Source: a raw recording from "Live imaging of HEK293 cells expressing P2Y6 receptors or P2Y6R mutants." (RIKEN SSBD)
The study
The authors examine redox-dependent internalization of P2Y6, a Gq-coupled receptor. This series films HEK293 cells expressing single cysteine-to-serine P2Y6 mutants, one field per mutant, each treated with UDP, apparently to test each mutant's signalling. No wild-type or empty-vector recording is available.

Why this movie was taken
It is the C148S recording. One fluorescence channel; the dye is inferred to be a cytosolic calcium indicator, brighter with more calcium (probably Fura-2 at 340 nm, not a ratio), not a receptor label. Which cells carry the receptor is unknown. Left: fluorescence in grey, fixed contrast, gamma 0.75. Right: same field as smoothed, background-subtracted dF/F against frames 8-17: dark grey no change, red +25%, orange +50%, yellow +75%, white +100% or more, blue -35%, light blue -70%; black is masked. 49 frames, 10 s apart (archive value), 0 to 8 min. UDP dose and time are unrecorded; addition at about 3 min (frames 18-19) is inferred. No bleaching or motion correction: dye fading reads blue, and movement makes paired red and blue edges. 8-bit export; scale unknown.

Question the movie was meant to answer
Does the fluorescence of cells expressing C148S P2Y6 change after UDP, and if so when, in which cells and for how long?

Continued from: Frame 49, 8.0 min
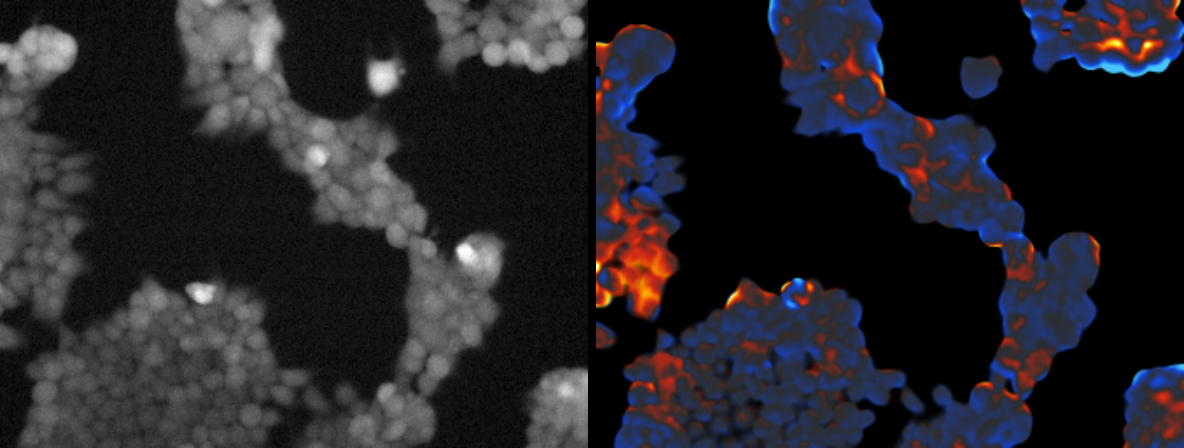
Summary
P2Y6 is known to drive Gq, phospholipase Cβ and IP3, which releases ER calcium; pumps then clear it and store-operated entry can prolong the rise. This movie shows only dye intensity, presumably tracking cytosolic calcium. At first the HEK293 islands were quiet apart from brief spontaneous pulses of about 20% in a few lower-strand cells (0.0 and 1.2-2.0 min). At 3.0 min about 40% of cells, in every island, rose within one 10 s interval, many lower-strand cells by 50 to nearly 100%, as expected for an agonist arriving through the bath; a few neighbours joined 10 s later. Most cells fell to half within about 40 s. Mid-strand cells oscillated from the onset, with peaks every 30 s from 3.0 to 5.0 min and a last one at 5.7 min, shrinking from 60 to 35%, probably through IP3-receptor cycling on a falling drive. Some lower-strand and upper-right cells pulsed about every 20 s between 3.8 and 4.5 min. The left island's lower tip stayed raised to 8.0 min. The isolated bright cell and the rounded cluster never clearly responded; the large island responded only in scattered cells.

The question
Partly answered. Fluorescence clearly rises in many but not all cells: the field is flat at 2.8 min and responds at 3.0 min. The lower strand responds most uniformly; the upper and mid-strand, left, upper-right and lower-right islands and scattered cells of the large island also respond. Most clear over 1-3 min; mid-strand pulses end near 5.8 min, and the left tip remains about 25-35% up at 8.0 min, five minutes after onset. C148S therefore probably still signals. The four sister recordings of C46S, C52S, C119S and C159S also jump at 3.0 min, in roughly 20-45% of cells by a mean of 33-49%, against 43% here, so C148S does not stand out; but one field each, with unknown receptor levels, is no ranking, and none is a control. UDP timing is inferred, and without vector or wild-type recordings neither endogenous receptors nor reduced signalling can be excluded. Internalization was not measured.

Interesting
1. The cells that fire spontaneously lie where the later response is most uniform, yet they respond no more than their neighbours (about 40-70% above rest, against 65-97%). Extra receptor is therefore not the obvious reason; leaked nucleotides or restless IP3 receptors could be. Low confidence: few cells fire. Apyrase or a P2Y6 antagonist before UDP, with tagged receptor imaged in the same cells, would test this.

2. Two mid-strand cells peak together six times at 30-40 s spacing, while the cell lying between them fires out of step, 10 s ahead of them at 3.8, 4.3 and 4.8 min. A small local wave, shared ATP or similar intrinsic clocks could explain this. Oscillation and run-down are secure; coupling is a guess at 10 s sampling. Faster imaging with carbenoxolone or apyrase would separate these.

3. After the response, island margins lose signal beside inner gains: the upper-right and lower-right islands each creep away from their free edges by about 4% of a cell width, in opposite directions, between 3.3 and 8.0 min, having been still before. Cells may contract inward through calcium-myosin or Rho signalling. The brief field shift at 3.8 min does not explain it, but tilt or focus change might. A membrane marker, a vehicle control and a ROCK inhibitor would test it.

